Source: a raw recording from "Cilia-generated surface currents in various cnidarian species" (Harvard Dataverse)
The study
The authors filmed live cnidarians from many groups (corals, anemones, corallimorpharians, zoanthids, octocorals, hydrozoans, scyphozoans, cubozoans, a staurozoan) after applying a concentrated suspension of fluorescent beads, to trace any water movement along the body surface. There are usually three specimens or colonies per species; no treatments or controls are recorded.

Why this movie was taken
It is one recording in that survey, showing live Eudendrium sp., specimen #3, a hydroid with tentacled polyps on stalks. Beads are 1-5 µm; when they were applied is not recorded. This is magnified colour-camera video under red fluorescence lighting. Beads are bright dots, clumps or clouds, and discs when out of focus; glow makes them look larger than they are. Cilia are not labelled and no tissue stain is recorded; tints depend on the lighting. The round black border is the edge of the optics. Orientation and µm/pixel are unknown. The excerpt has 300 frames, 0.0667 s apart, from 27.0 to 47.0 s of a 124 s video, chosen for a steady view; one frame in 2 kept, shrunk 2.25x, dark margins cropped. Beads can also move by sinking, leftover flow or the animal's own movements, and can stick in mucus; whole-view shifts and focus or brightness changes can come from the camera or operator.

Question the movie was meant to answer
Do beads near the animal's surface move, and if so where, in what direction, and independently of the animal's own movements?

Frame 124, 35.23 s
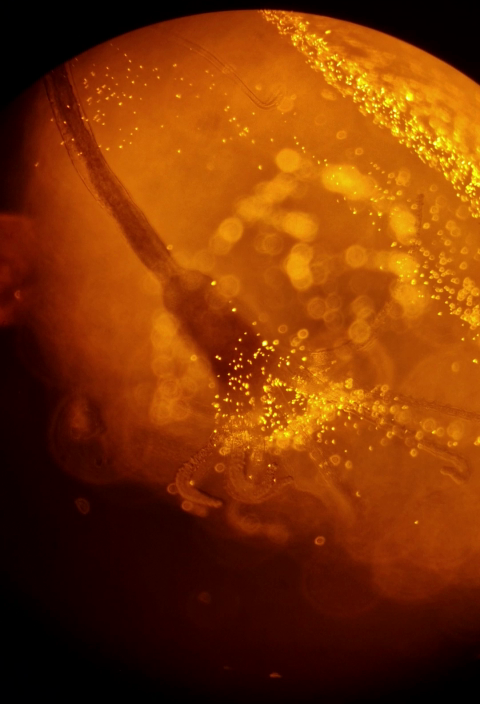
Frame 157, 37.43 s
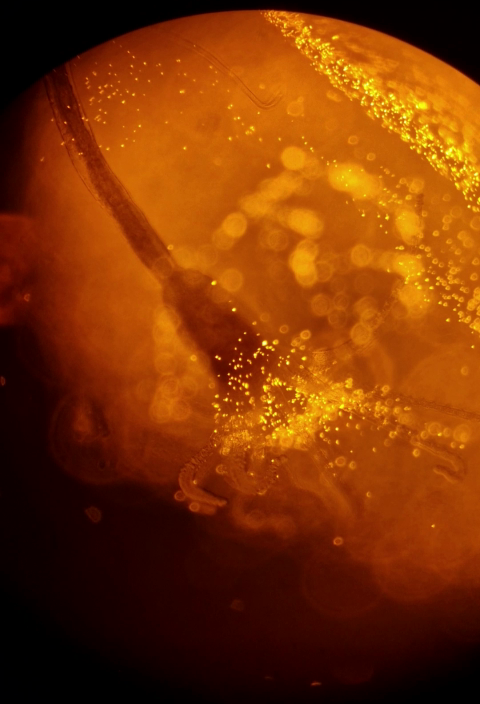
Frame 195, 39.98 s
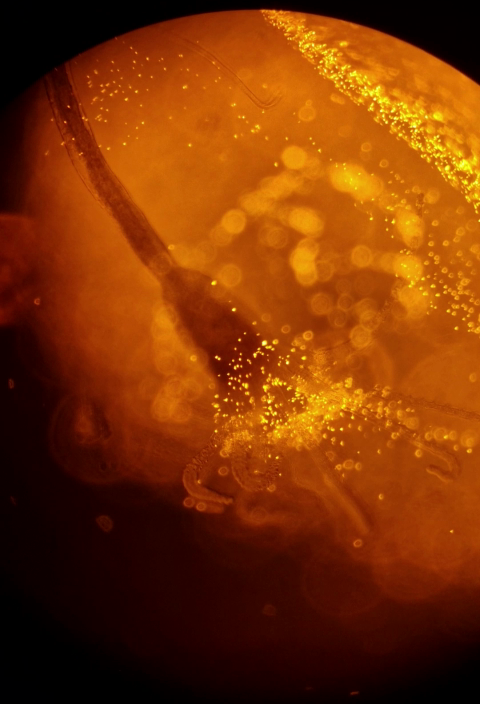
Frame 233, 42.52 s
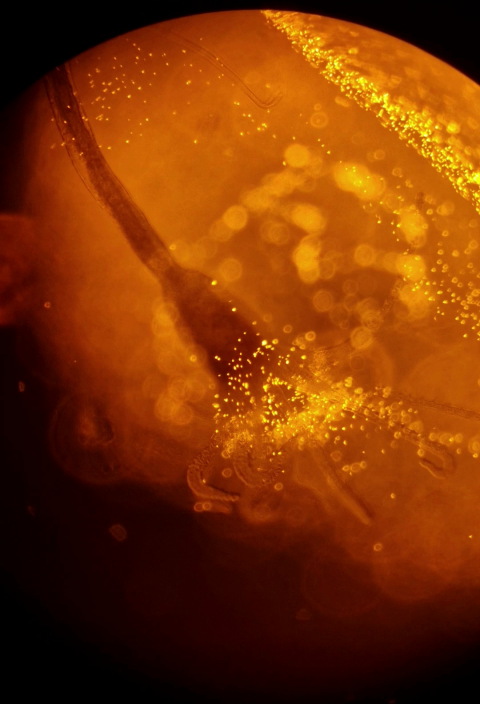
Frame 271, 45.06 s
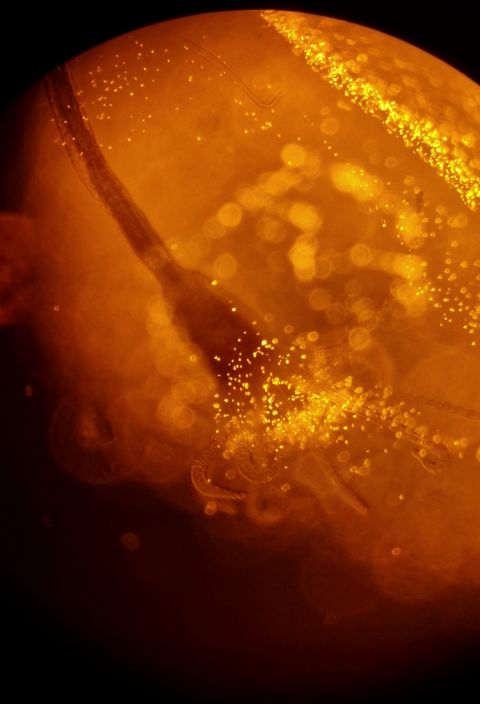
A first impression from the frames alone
A particle beside the hydranth moves straight out from the flank, at least as fast as clumps farther away. Seen: one blurred disc starts over the hydranth flank and moves steadily outward, roughly across the body axis, while beads stuck on the body stay still. By eye its path from about 34 to 47 s is equal to or slightly longer than the paths of clumps farther out. It also appears to keep moving outward around 38-41 s, when the clumps nearly stop. The notes describe water slowed near the animal, which fits the side beyond the tentacles but not obviously this flank. Inference: an outward transverse flow may be superposed on the unsteady drift. Possible sources are water crossing over or under the body, out-of-plane upwelling, lamp-warmed water rising off dark tissue, or weak ciliary pumping. A different depth could also explain the speed.

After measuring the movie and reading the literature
Bead beside hydroid just rides drifting water
A blurred bead that seems to leave the side of a hydroid polyp moves like the other beads in an out-of-focus layer of drifting water, with no extra outward push, so this one bead gives no evidence that the animal pumps water.

No dead polyp, bead-only dish, dimmed-light control or depth scale exists here, so what drives the water is untested. What can be tested is whether this disc behaves differently from other beads in its layer. It does not, measurably.

One disc drifts away from the flank of a Eudendrium polyp. It was already at the flank in frame 1. From frame 103 to 300 it moved 31 shrunk pixels (uncertain by 2-4) against 18-26 for 6 of 6 clumps, while three stuck beads moved about 1. So the speed claim holds. It did not go straight out: 27 px outward and 16 px toward the stalk. Around 38-41 s its outward motion fell from 13.0 to 3.2 px as the clumps' fell too; it kept slightly more than any of the six clumps, but most of what persisted was toward the stalk.

A fast particle beside a still wall is puzzling only if it is really beside it. Its blur radius, 11-12 px, matches most clump discs and exceeds the 4-6 px of drifting beads near the tentacles. It shares the clump layer's sideways sway (gain 0.90, r 0.99), as 6 of 6 clumps do and 0 of 6 near-focus or stuck beads do. It is not dimmed over the dark tissue, so it is probably on the objective side. Projection therefore makes it look adjacent to the flank. Its gain is lower in 3 of 4 windows (0.73-0.80), so it may be somewhat nearer the animal than the clumps.

A flow field fitted to seven other particles predicts more outward motion than the disc shows in 4 of 5 windows, and 0.3 px less in the slow spell. This fit extrapolates, errs by up to 4.7 px for the others, and would absorb smooth animal-driven flow. Nine other blurred discs over or upstream of the body all moved with some component in the same direction, from 1 to 37 px; 7 of 9 shared the sway and 2 did not, and three tracks were weak. Motion in one direction on both sides of the body fits passing water rather than outflow from one flank. No disc was followed across the full body width; the crossing is read from the displacement map.

That the polyp bends the stream is inferred; a dish eddy could look alike. Both other Eudendrium movies also show curved drift past still bodies, but I did not isolate a matching disc there. Shrinking and halving the frame rate should not create a 31 px path; the 20 s excerpt hides what came before.

The source paper, which I opened, reports no surface currents in hydrozoans and beads pipetted a few millimetres above animals in shallow water. My measurements agree and add nothing new of substance.

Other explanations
1) Weak ciliary or body-driven outward flow at this flank: about 4%. For: there is outward motion, and slightly more of it than in 6 of 6 clumps in the slow spell. Against: no outward excess over the field in 4 of 5 windows and only +0.3 px in the fifth; defocused layer; source paper finds no surface currents in hydrozoans. Detection limit about 2-4 px, so smaller flow is untested.
2) Lamp-warmed convection: about 5%. For: smooth curved field. Against: the same direction of motion on both sides of the body. No vertical view or light control, so not excluded.
3) Optical shift of defocused light: could explain the shared sway (about 15% for that part), not easily the steady, spatially graded drift with still body beads. The sway marks depth either way.
4) A dish-wide eddy from bead application rather than bending by the polyp: about 30% as the cause of the curvature; the disc is still a passive rider.

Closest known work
PMC13111671 (opened; passages and Methods): same dataset and question; no cilia-driven surface flow in hydrozoans. My result agrees and leaves nothing new beyond a worked account of one passive particle.
PMC10038146 (abstract opening in search only): gorgonian branches and polyps modify ambient flow; a similar obstacle effect in other animals.
PMC10396340 (abstract opening in search only): Hydra contractions stir fluid at the tissue; muscle-driven, whereas stuck beads here moved about 1 px.
PMC12377810 (abstract opening in search only): inflow made by pulsating corals; active pulsation, unlike this.

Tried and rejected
Plain and fixed-template tracking slipped before about frame 140 because of overlapping discs and stuck beads. They were replaced by background-subtracted, masked tracking guided by positions read by eye, so the early path is partly manual. First upstream tracks without masking gave gains 1.01, 1.01, 0.64, 0.59, 0.11 and -0.01: only 2 of 6 near 1. The 0.11 came from a disc overlapping a stuck bead; masked, that disc gives 0.79. The lower-left disc stays near zero in both. No repeated frames: minimum frame difference 0.61. Searches for hydroid feeding flow and boundary layers found no closer paper.

